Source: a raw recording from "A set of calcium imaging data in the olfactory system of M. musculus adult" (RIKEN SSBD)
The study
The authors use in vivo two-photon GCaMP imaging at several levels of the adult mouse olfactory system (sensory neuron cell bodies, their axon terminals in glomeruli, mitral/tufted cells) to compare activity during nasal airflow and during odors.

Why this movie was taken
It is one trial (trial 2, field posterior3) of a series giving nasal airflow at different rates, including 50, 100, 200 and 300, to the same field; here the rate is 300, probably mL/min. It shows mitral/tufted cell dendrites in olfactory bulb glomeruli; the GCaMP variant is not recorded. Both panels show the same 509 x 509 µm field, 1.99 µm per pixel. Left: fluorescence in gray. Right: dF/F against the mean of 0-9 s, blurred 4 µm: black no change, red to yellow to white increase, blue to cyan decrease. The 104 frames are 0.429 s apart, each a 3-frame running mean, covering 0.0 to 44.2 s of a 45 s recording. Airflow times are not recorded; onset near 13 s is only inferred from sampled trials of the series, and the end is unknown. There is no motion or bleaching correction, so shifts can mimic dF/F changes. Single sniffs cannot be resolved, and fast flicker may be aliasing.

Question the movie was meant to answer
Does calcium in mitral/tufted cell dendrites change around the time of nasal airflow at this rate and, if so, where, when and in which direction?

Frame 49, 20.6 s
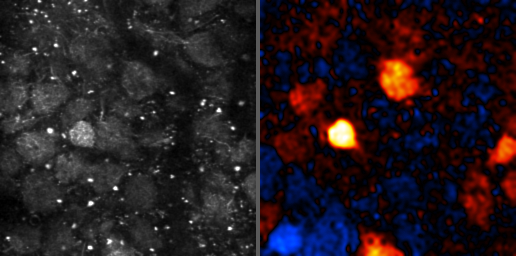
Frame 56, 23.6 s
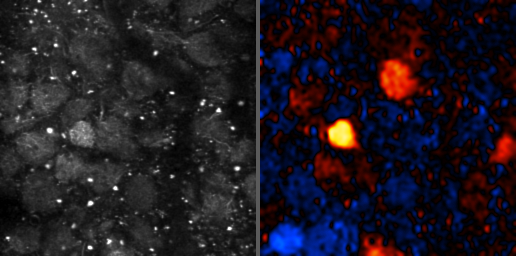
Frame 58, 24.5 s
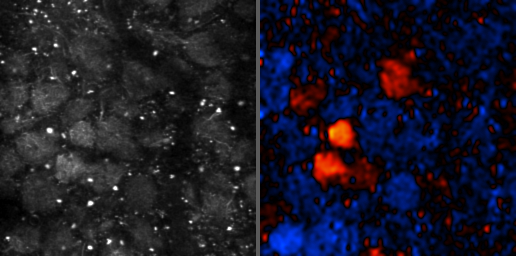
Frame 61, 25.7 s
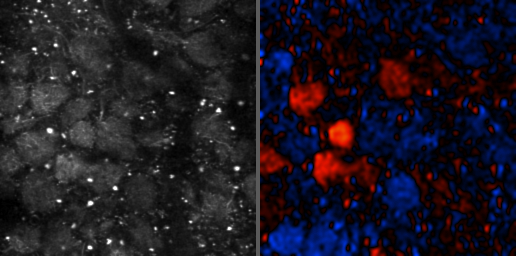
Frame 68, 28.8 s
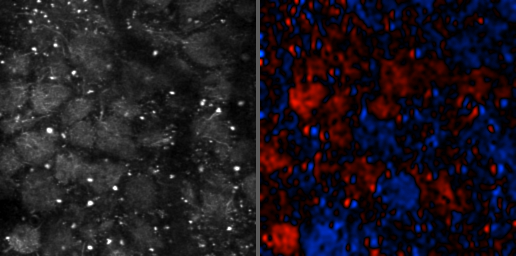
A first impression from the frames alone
Two-stage shut-off: a plateau of about 3 s after the inferred airflow end, then a second abrupt fall. Seen: the tuft falls steeply at 23.6-24.5 s, is still clearly raised and nearly level from 24.9 to 27.5 s, and is almost at its mean by 28.8 s. Established: passive indicator decay slows with time and should not accelerate after a plateau. Inference: self-sustained activity among coupled mitral/tufted cells of this glomerulus, or residual receptor drive, holds calcium up until inhibition or a breath change ends it. Aliased breathing is an alternative.

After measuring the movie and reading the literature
Airflow response ends with fast-then-slow rippled decay
In all four strong-airflow trials one glomerulus loses most of its signal in about a second and then fades over several more seconds, while the apparent plateau and second drop seen in one trial are not favoured in the other three and could be slow ripples on that fading tail.

The tests that would settle the mechanism cannot be run: airflow and breathing were not recorded, and receptor terminals were not imaged in this glomerulus.

The first reader saw the strongest airflow responder stop in two stages, with a level shelf of about 3 s, and proposed self-sustained activity later switched off. The pixels bear out part of this. The tuft drops from 1.65 to 0.64 dF/F between 23.2 and 24.5 s, remains raised, and reaches 0.11 by 28.7 s. The shelf slopes, losing about a quarter of its height, and the later drop of 0.27 in three frames is no larger than the largest ripple drop during airflow (0.30).

The residual signal is genuine tuft signal: confined to the tuft, and not produced by lateral drift, saturation or the neighbour that brightens at offset. The 3-frame running mean cannot create a 3 s shelf, though it turns noise into ripple.

A fast fall then slower tail occurs in 4 of 4 rate-300 trials. The shelf is weakly favoured in the main trial (p = 0.07-0.17) and in 0 of 3 repeats, with injected shelves found at power 0.93-1.0. The four-trial mean clearly favours one exponential, but averaging would blur shelves of varying length.

Several measurements go the other way. Three of four rate-300 trials fall quickly between 27.5 and 28.8 s. Residuals of trials 1 and 2 correlate at 0.60. The 200 trial favours a shelf, p = 0.02-0.05, with an earlier break, though only in some fit windows. Starting the fit at 25.7 s turns trials 3 and 4 slightly positive. The 100 trial had no power. A held state of variable length is therefore not excluded; I give it about 18%.

Passive decay should not accelerate, but ripples can imitate acceleration. Their strongest period is 2-3 s during airflow and 2.6-4.8 s in the tail. Whether they are real modulation or aliased breathing is unknown.

Tails differ between glomeruli. Of six airflow-active regions, three keep more than a fifth of their signal in all four trials, two keep little, and one keeps none. The cause, residual receptor drive, tuft circuitry or indicator load, is untested. One field, apparently one animal, was counted.

Prolonged mitral/tufted excitation beyond sensory input is already described for odors (PMC6597857), as is long-lasting post-odor activity (PMC13066794). The probable source, Iwata et al. 2017, could not be read. What is left is a repeatable slow tail after presumed airflow offset, with a two-stage shape that is not established.

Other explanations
1. True held state ended by an active event at variable time (about 18%): for, the main trial (p = 0.07-0.17) and the 200 trial (p = 0.02-0.05) and the near-28 s falls in 3 of 4 rate-300 trials; against, 0 of 3 repeats favour it in the main window and fits depend on window.
2. Airflow tapering or a second mechanical event near 28 s (about 7%): for, the same three falls; against, trial 4 lacks it and the right glomerulus is below baseline by 25 s. Airflow was not recorded.
3. Shift, focus, bleaching, saturation, or bleed from the adjacent offset-responding glomerulus (about 5%): against, checks. Brief axial motion could not be tested.
4. For the tail only: slow indicator decay after a larger load. Against, the upper glomerulus, with a smaller pre-offset signal, keeps 0.25-0.35 in 4 of 4 trials against 0.24-0.28 for the centre. Not excluded, as cell type and expression may differ.

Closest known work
Nearest opened: PMC6597857 (passages): mitral/tufted imaging; excitation that outlasts any sensory input, often longer than a 4 s sniff interval, attributed to intrinsic bursts or external tufted drive; also small post-odor transients attributed to incomplete odor clearance. Same: slow excitation in the same cell class. Differs: odor, single artificial inhalations. Left as new: only that a slow tail also follows presumed airflow offset in this field.
PMC13066794 (passages): mitral/tufted glomerular dendrites in awake mice, odor-specific activity through 50-s intervals after offset. Same: persistent post-stimulus tuft signals. Differs: odor, ensemble analysis.
PMC3578271 (passages): offset responses in juxtaglomerular cells; relevant to the neighbour that turns on, not to this tail.
PMC13116878 (passages): summarises the Iwata study, airflow driving about 50% of glomeruli in sensory axons and about 80% in mitral dendrites; no offset dynamics in the passages read.
PMC8474650 (opened, no matching passage).

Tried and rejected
Bleed from the adjacent offset-responding glomerulus. Lateral motion and saturation. The first shelf fit forced a flat shelf and capped tau at 0.8 s; replaced in a check and again in a check (slope to 0.12 per s, tau to 1.4 s, null matched to each trial). The 3-frame running mean: in simulation it spreads a step by about one frame each way and leaves an exponential convex, so it cannot make a 3 s shelf, but it smooths noise into ripples and makes neighbouring frames dependent; the surrogates keep that dependence. Matching breathing: impossible, no trace. Single-trial log slopes: tail tau 3.2 to 16 s between rate-300 trials, too ripple-dependent.

